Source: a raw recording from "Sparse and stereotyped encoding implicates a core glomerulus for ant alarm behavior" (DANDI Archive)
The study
The authors image odour-evoked calcium signals in the antennal lobe, the brain's first smell centre, of living clonal raider ants (Ooceraea biroi). They ask how alarm pheromones are represented across glomeruli and how alike this is between individuals.

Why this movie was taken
It is one of many recordings, each of one odour in one ant (alarm pheromone, general odorant or paraffin oil control), and belongs to the general odorant set. It was not chosen for what it shows. A 55-day-old worker expresses GCaMP6s in olfactory sensory neurons (ObirOrco-QF2, 15xQUAS-GCaMP6s); their axons brighten as calcium rises. Right antennal lobe, two-photon; up is lateral, right anterior, though the picture may be rotated or mirrored. 48% isopropanol is given from 2.3 to 7.3 s; 40 volumes at 0.83 per second, 0 to 47.18 s. Left: fluorescence, maximum projection of 8 planes (35-140 µm deep), dim planes brightened. Right: largest dF/F among planes against the first two volumes, black 0% or less, white +260%; falls are not shown. Depth is lost. Sideways shifts were corrected per plane; bleaching was not corrected. Movement or depth drift can cause speckle, patches or bright edges on the right. Pixels 0.385 µm.

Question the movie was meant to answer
Does fluorescence in the antennal lobe change around the isopropanol pulse, and if so where, when and for how long?

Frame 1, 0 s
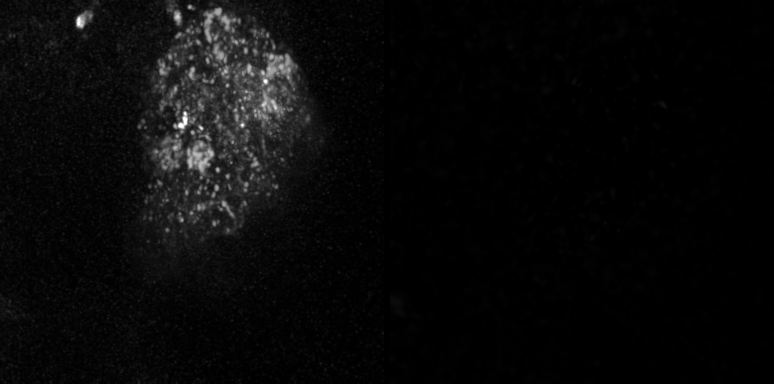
The antennal lobe is at rest, about 2 s before the odour arrives. Here the axons of olfactory sensory neurons from the antenna end in glomeruli, balls of synapses where they contact projection neurons and local interneurons. In insects generally, neurons with the same receptor converge on one glomerulus, so an odour is read as a combination of active glomeruli; clonal raider ants have about 500. Odorant receptors form channels with Orco; when odour opens them, the neuron depolarises, spikes reach the axon terminals, and calcium enters through voltage-gated channels to trigger transmitter release. GCaMP6s, driven from the Orco promoter, reports that presynaptic calcium, not the response of the downstream neurons.

At rest the indicator already outlines the lobe as densely packed puncta and short strands, probably axon terminals and varicosities, with a few brighter clusters that may be glomeruli. This brightness mixes indicator amount, axon density and resting calcium, so it does not show which glomeruli are active. The dF/F map is nearly empty, as it must be, because this volume is half of its own baseline. The pulse will test whether isopropanol, a simple short alcohol, recruits few glomeruli or many, and how long their calcium stays raised.

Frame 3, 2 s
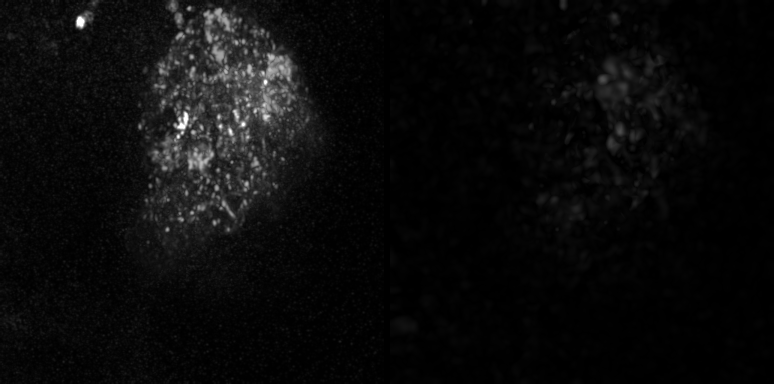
The sensory neurons have not clearly responded yet. This volume begins about 2.4 s in, just as the isopropanol valve opens, and the odour must still travel to the antenna, open receptors and raise calcium in the terminals. In similar recordings from this ant, calcium responses were typically not detected in the first five volumes (PMC11265976). The dF/F map was almost blank one volume earlier, when it was still part of its own baseline. It now shows faint, rounded patches in the lateral half of the lobe and a few near its middle, far below the top of the scale, while fluorescence across the lobe is only about 4% above baseline.

The tissue has also shifted. Several axon puncta have appeared, dimmed or changed shape between these volumes, and one resting cluster has faded, which suggests the ant's brain moved in depth. Because this is the first volume outside the baseline, any such movement shows up here at once. The patches are therefore more likely movement than sensory neurons already firing, although a very early, weak rise in calcium is possible. A real response should grow in the same places during the pulse.

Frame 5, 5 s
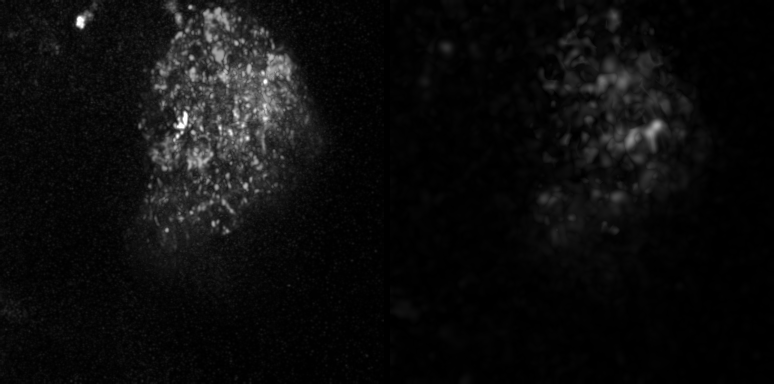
The isopropanol valve has been open for about 2.5 s, and sensory axons in part of the lobe are now probably raising their calcium. The onset is abrupt. A branched patch in the middle of the lobe toward its anterior side, perhaps neighbouring glomeruli, has become the strongest dF/F: the bend of its anterior arm went from about 12% to 90% in one volume. The lateral group rose at the same step, from about 23% to 37%. Odour travel to the antenna and the rise of GCaMP6s could account for the delay after the valve opened. Continued sensory neuron firing, with calcium entry outpacing clearance, would drive such a climb.

The earlier faint lateral patches hardly grew in the volume between, and their fine pattern matches this one only loosely, so I do not count them as the start of the response. Movement is still mixed in: the resting puncta have blurred and shifted, thin curved edges have appeared in the lateral posterior part, and a few medial spots lasted only one volume. The branched patch only partly overlaps the small cluster that brightened there first, so it could also be an axon-rich structure moving into an imaged plane. Growth in the same places, and a fall after the odour stops, would strengthen the case for calcium.

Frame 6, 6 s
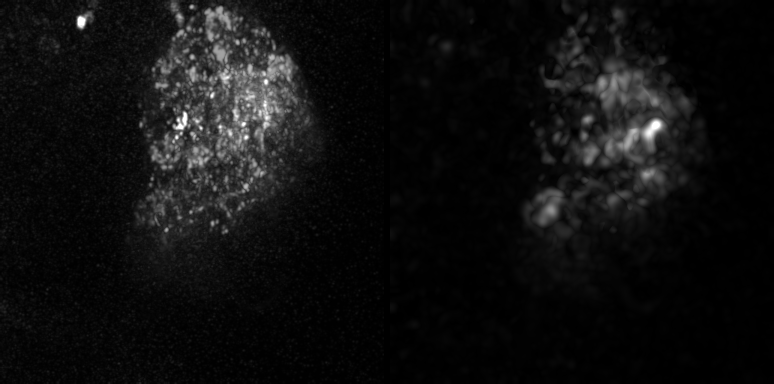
Calcium is probably still climbing in the sensory terminals, and more glomeruli appear to be joining, while isopropanol is still flowing about 4 s after onset. The branched patch toward the anterior side has kept its place and outline while its tip has risen to near the top of the dF/F scale. This makes local calcium entry more likely than I allowed last time, although a lasting depth shift could also hold its shape. The lateral patches have strengthened into a broader group, so the increase is not confined to one site.

A large rounded cluster now stands out at the medial posterior edge, where only faint spots lay before. It could be a glomerulus, or several, whose neurons are less sensitive or slower to respond. However, axon puncta have newly appeared there in the fluorescence, so tissue moving into the imaged planes could explain it too. The thin curved edges in the lateral posterior part also still look like movement.

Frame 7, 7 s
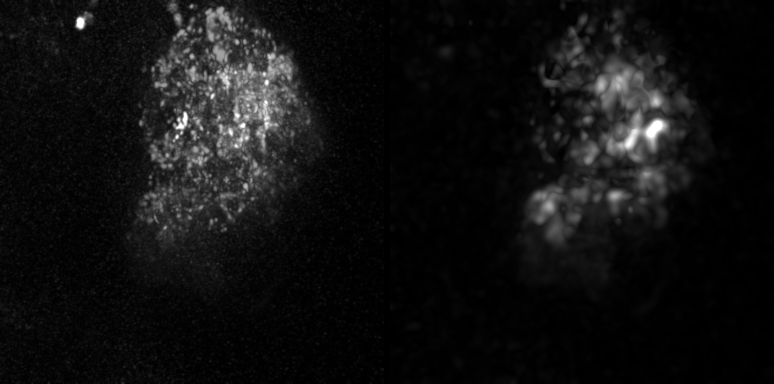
Calcium is probably still rising in sensory terminals as the isopropanol valve closes, since this volume begins at about 7.3 s and the dF/F still shows no general fall. Growth is uneven. The second arm of the branched patch has climbed steeply beside the first, and both now approach or reach the top of the scale. Two neighbouring glomeruli with different sensitivity or timing would fit, as would two parts of one. The lateral group has risen more modestly, while several small posterior spots and a patch on the anterior medial side are flat or slightly weaker, so the lobe is not brightening uniformly.

The medial posterior cluster has persisted and spread medially, and another spot has appeared along the medial border. Its persistence favours a slower response, but a faint haze now extends beyond the medial edge, so depth drift could contribute. The curved lateral posterior edges remain suspect. With the valve shut, the decay becomes the test.

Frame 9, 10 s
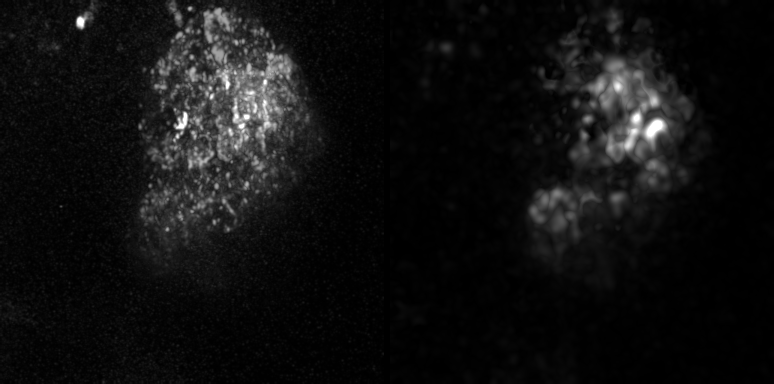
The response has just passed its first peak. Mean dF/F was highest at about 8.5 s, roughly 1.2 s after the isopropanol valve closed, and has now slipped by about an eighth, so calcium may be beginning to clear from some sensory terminals. The fall lies mainly in the medial half. The medial border spot has halved in a single volume, and the medial posterior cluster and small posterior spots have dimmed. Both arms of the branched patch and much of the lateral group remain strong, and the knob at the lateral end of the second arm has brightened to nearly 200%. The first arm's tip is at the top of the scale, so a further rise or small fall there would be hidden.

Lingering odour on the antenna, continued firing in the more sensitive neurons and slow GCaMP6s decay could each sustain the signal. They cannot be separated here, although the unequal decline suggests that indicator kinetics alone are not enough.

The medial structures fell together and quickly, and axon puncta have shifted again, so part of that fall may be tissue moving in depth rather than calcium leaving the terminals. The haze beyond the medial edge has eased only slightly. The post-odour test is therefore only partly met: there is local decline, not yet general recovery.

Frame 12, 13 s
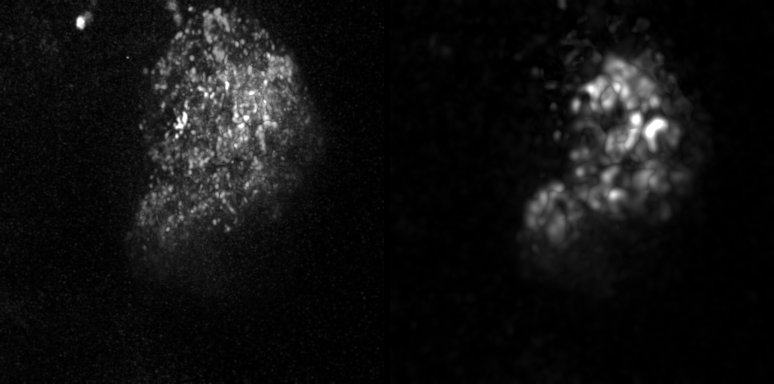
Calcium has not recovered about 6 s after the valve closed. After a dip at about 11 s, mean dF/F is back at the height it reached just after the pulse. Much of the regained signal is in the medial half: the medial border spot strengthened first, then a group of rounded patches filled the gap between the branched patch and the medial posterior cluster, which also brightened again. The lateral group has climbed too, to about 95%, the highest it has reached so far.

If real, this late rise means sensory neurons feeding these glomeruli are still firing, perhaps because odour lingers or their receptors respond slowly. Slow GCaMP6s decay could prolong a signal but not raise it now.

The medial half fell and recovered as one block, and axon puncta have changed in the same band, so depth drift is a strong alternative there, including for the medial fall I described last time. Faint patches along the anterior edge have faded. The branched patch keeps its place and near-maximal dF/F, the second arm has lengthened, and the lateral group rises steadily in fixed positions. Lasting calcium is most credible in those two places.

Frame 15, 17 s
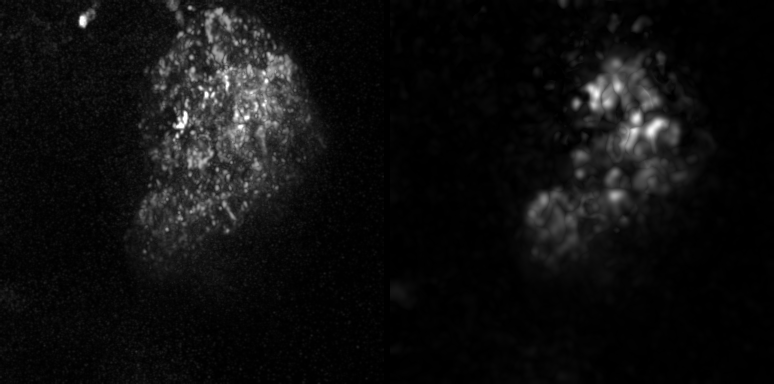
Calcium is probably starting to fall across much of the lobe, about 10 s after the valve closed, but many terminals remain well above baseline. The rounded patches that filled the medial half have mostly dimmed or broken up, the medial posterior cluster is weaker, and the most lateral patch has faded. Less sensory neuron firing, with calcium being pumped out of the terminals and GCaMP6s slowly releasing it, would fit this uneven decline.

Movement still contributes: the medial border spot dimmed for two volumes and then returned, and the ring-like patch posterior to the branched patch broke into fine strands in one volume. Such reversals suggest that some of the late medial spread I described was tissue shifting in depth rather than new glomeruli joining.

The branched patch and the lateral posterior group keep their places, although the branched patch's near-maximal area has shrunk. They remain the best evidence for calcium outlasting the pulse, with lingering odour or continued firing as possible causes.

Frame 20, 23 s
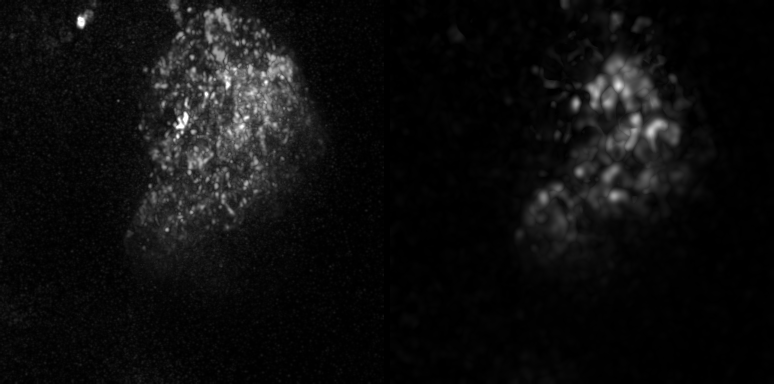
Calcium is probably clearing slowly from the sensory terminals, but recovery is still incomplete almost 16 s after the valve closed. The first arm of the branched patch and the brightest posterior part of the lateral group have dimmed gradually in place, and the medial posterior cluster has weakened too. No lasting new patch has joined. This slow fall in fixed positions fits sensory neurons firing less as calcium is pumped out, although uncorrected bleaching would also lower dF/F. GCaMP6s usually decays within a few seconds, so such a long tail suggests continued firing, perhaps driven by lingering odour, or a lasting depth shift.

Movement is clearer elsewhere. The medial border spot nearly vanished and then returned, while the patch posterior to the branched patch changed from strands to a rounded outline and back. New thin edges appeared along the lateral posterior side in the last volume. These reversals are not good evidence for separate glomerular responses.

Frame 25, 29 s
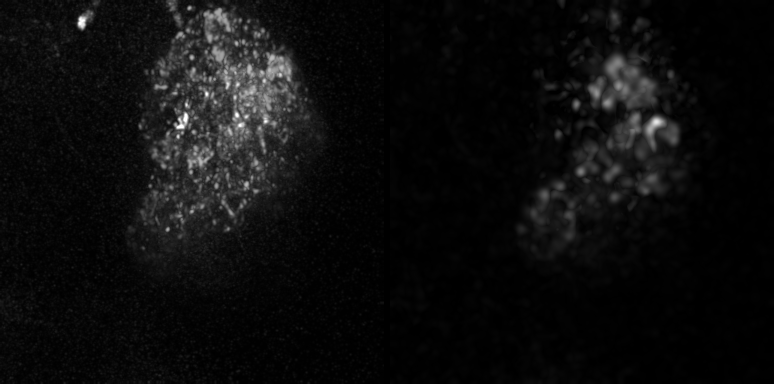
Calcium is probably still clearing from many sensory terminals, but unevenly, and the lobe has not returned to baseline almost 22 s after the valve closed. The lateral group ends dimmer in its fixed positions, with its brightest posterior spots reduced, and the medial posterior cluster has faded to a weak ring. Reduced sensory neuron firing and calcium removal would fit, with bleaching possibly adding to the fall.

The branched patch has not followed: its first arm held its level and then brightened at the bend before easing slightly. The gradual dimming I described there has therefore stalled. Continued firing in those neurons could hold calcium up, but so could a lasting depth offset.

Movement is clearest just posterior to it, where the strands became a filled oval for two volumes and then strands again, while axon puncta in the fluorescence shifted too. The medial border spot dimmed sharply only in the last volume, so its loss needs confirmation.

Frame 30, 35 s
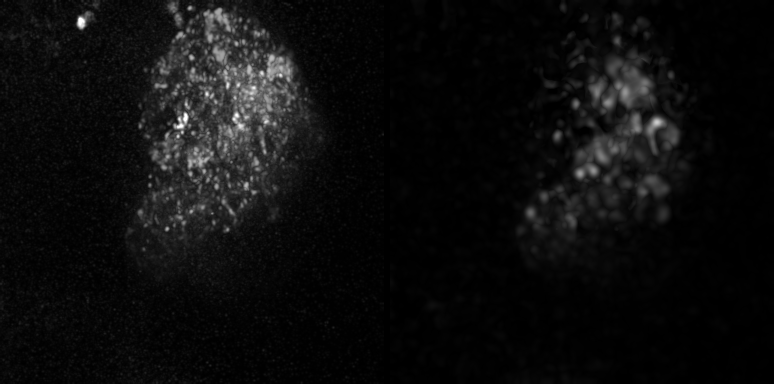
Clearance has nearly stalled: almost 28 s after the valve closed, many sensory terminals still read above baseline. The first arm of the branched patch and much of the lateral group hold their places with at most slight dimming. Weak continued firing, perhaps from lingering odour, could keep calcium entering these terminals, but a lasting depth offset from the first two volumes would also give a plateau that never returns to zero.

Movement dominates the medial half. The medial border spot, whose loss I left open, came back strongly for two volumes and then disappeared. Rounded patches along the anterior medial side appeared, nearly vanished and reappeared in successive volumes. GCaMP6s usually decays too slowly for such switching, so the tissue is probably moving between depths.

A pair of small rounded spots posterior to the branched patch brightened and has lasted four volumes. Late activity in those terminals is possible, but so long after the pulse, a depth shift is likelier.

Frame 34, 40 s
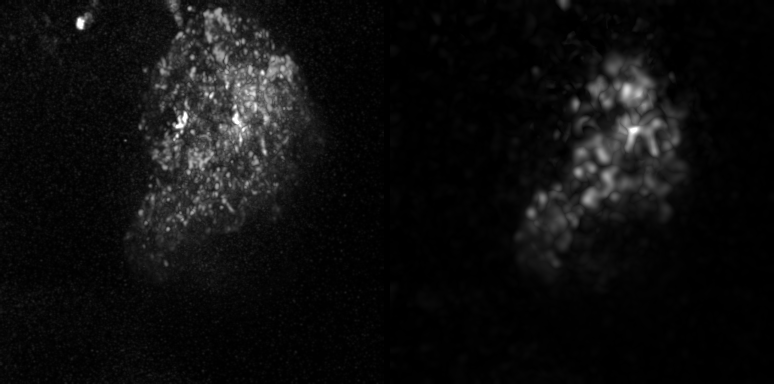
Sensory terminals still read above baseline almost 33 s after the isopropanol valve closed, but the new brightening is more likely tissue movement than a second odour response. The second arm of the branched patch, which had faded, rises again over four volumes to near the top of the dF/F scale. Its stem is where it was during the first response, but its lateral end is now forked into a Y-shaped strand. Meanwhile the bend of the first, hooked arm dims. A compact axon cluster close to the strand also brightens in the fluorescence. Renewed calcium entry in these terminals is possible, but opposite changes in adjacent structures fit an axon-rich structure moving into an imaged plane.

Patches across the medial half appear, fade for two volumes and return in similar places, as if the lobe were revisiting one depth. A bright spot at the medial posterior edge lasts only one volume. The lateral group keeps its place and brightens at one spot in the last volume, so the near-stalled clearance I described has not resumed; some continued firing remains possible.

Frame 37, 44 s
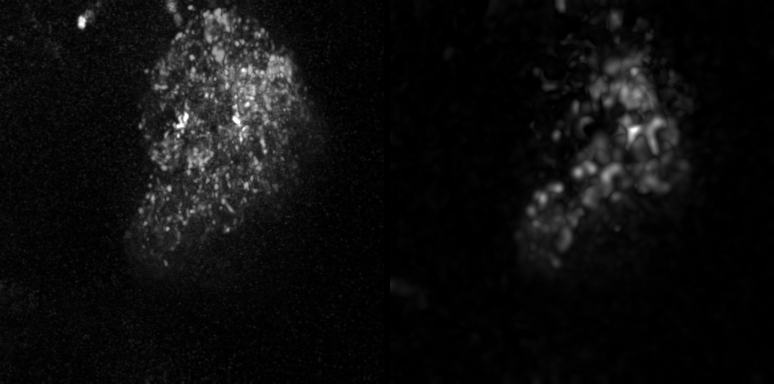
Sensory terminals still read well above baseline about 36 s after the valve closed, with no new response spreading through the lobe. The spot in the lateral group that brightened in the last note, really a pair, stays bright for one more volume and then dims over two. The medial patches do the reverse, fading for one volume and returning in much the same places. Independent calcium changes could do this, but tissue tilting or moving between depths is likelier, especially as ragged thin edges reappear along the lateral posterior side.

The Y-shaped strand stays near the top of the dF/F scale, while the bend of the hooked arm beside it brightens again, so their opposite changes in my last note did not continue. Patches just posterior to the strand fade, leaving a darker gap. Weak continued firing could sustain the strand and arm, but a lasting depth offset explains such a plateau equally well, so the end of the odour response cannot be timed here.

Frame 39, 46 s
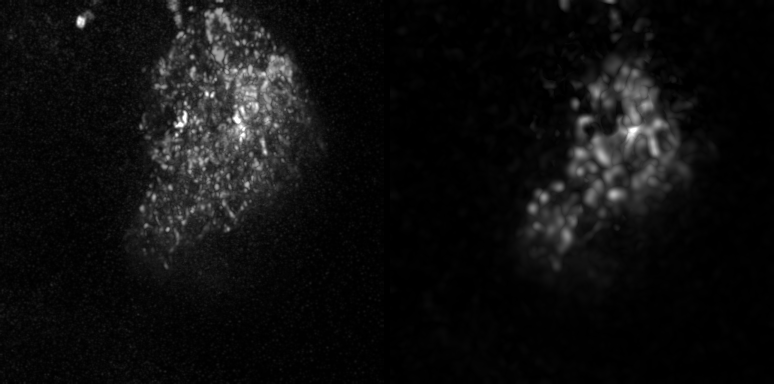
Sensory terminals still read well above baseline almost 39 s after the valve closed, near the end of the recording, but the medial brightening is probably not a new odour response. The medial patches dim and break up for one volume, and then much of the medial half brightens together: an elongated patch narrows the dark gap posterior to the Y-shaped strand, and the medial border spot flares again in the place it has occupied since the pulse. Calcium could rise that fast, but this spot has appeared and vanished many times with no new stimulus, and axon puncta change in the same band of the fluorescence, so tissue moving in depth fits better. The ragged lateral posterior edges fade as well.

The strand, the hooked arm and much of the lateral group keep their places without a clear decline. The best-supported response is therefore the build-up during isopropanol in the branched patch and lateral group, followed by partial, uneven decline. Continued firing or a lasting depth offset could explain the remaining plateau, so its duration is unresolved.

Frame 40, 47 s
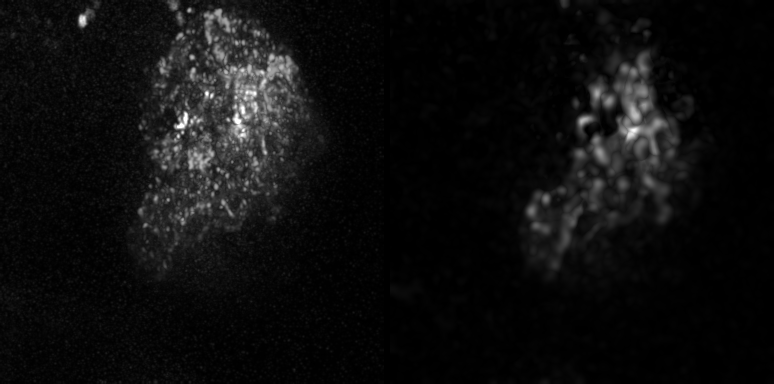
Sensory terminals end the recording still above baseline, almost 40 s after the valve closed, and this last volume shows no recovery that can be read as calcium clearing. The medial border spot is gone after one volume and the medial half dims with it, undoing the last rise, while elongated patches appear beside those that fade. Calcium could rise in new terminals this fast, but GCaMP6s normally falls too slowly for such abrupt losses. Tissue moving in depth is likelier, especially as axon puncta change in the fluorescence.

The Y-shaped strand stays bright, one limb of the hooked arm dims, and parts of the lateral group hold or brighten slightly, so the plateau is not uniform. Isopropanol probably raised calcium in a subset of glomeruli from about 2.5 s after the valve opened, but without a return to baseline, when it ended remains unknown.

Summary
Olfactory sensory neurons carry odour signals from the antenna into glomeruli of the antennal lobe, where calcium entering their terminals triggers transmitter release. GCaMP6s reports that presynaptic calcium. Before the pulse, dF/F was nearly empty. Faint patches at 2 to 4 s were probably movement. From about 4.8 s, 2.5 s after the valve opened, a branched patch toward the anterior side and a lateral group rose together, and a medial posterior cluster joined by 6 s. Mean dF/F peaked at 8.5 s, when lobe fluorescence was about 27% above baseline. Sensory neuron firing in many glomeruli probably drove this rise.

After the valve closed at 7.3 s, dF/F dipped, returned to its peak at 13 s as the lateral group reached its maximum, then fell to about half by 29 s. A plateau followed, with a slight rise after 40 s: the second arm of the branched patch brightened again as a Y-shaped strand and medial patches came and went, more likely from movement than new responses. Lobe fluorescence ended about 14% above baseline.

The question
Yes, fluorescence changes around the pulse. It rises from about 4.8 s, peaks at 8.5 to 13 s, and is strongest in the branched patch, the lateral group and the medial posterior cluster; about 40% of the lobe exceeds 50% dF/F at the peak. A second isopropanol recording carrying the same subject label begins in the same volume, in much the same regions, and also stays raised, which makes chance movement an unlikely cause of the main response. Two other ants given isopropanol brightened by 6% or less, so the strength is not general. Decline is partial and there is no return to baseline by 47 s, so duration is at least 40 s or unresolved, because a depth shift may hold up part of the plateau. No paraffin oil control was compared, so odour specificity is not shown.

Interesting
1. The branched patch and lateral group start together, while the medial posterior cluster lags slightly, in both recordings from this ant. Its receptors may be less sensitive or slower. Low to moderate confidence, because one volume takes 1.2 s. Faster single-plane imaging across concentrations, with a calcium-insensitive red marker, would test it.

2. Raised fluorescence outlasts the pulse by almost 40 s, longer than GCaMP6s decay should explain. The second isopropanol recording keeps a similar plateau and 3-hexanone in this ant decays slowly too, whereas weakly responding ants end below baseline. This favours lasting calcium over depth offset alone. Odour may linger, or neurons may keep firing, as fly sensory neurons briefly do after strong pulses (PMC4994068). Moderate confidence in the persistence, low in its cause. A photoionisation detector, sensillum recordings and depth correction would separate these.

3. The lateral posterior lobe contains labelled axons but brightens only briefly, by about 27% near 8 s, and is close to baseline by 18 s; the second isopropanol recording shows the same. Just medial to it, fluorescence falls a few percent below baseline, which this map hides. Those neurons may respond briefly, or presynaptic inhibition may lower their calcium, but odour-locked movement could mimic both. Moderate confidence in the pattern, low in inhibition. Signed dF/F maps and GABA receptor blockers would test it.

4. In earlier work, 48% isopropanol often evoked very broad responses in ants two to three weeks old but not in 60-day-old ants (PMC11265976). This 55-day-old worker still responds broadly. Individual variation is a likely reason, but one ant cannot show it; repeats across ages would.

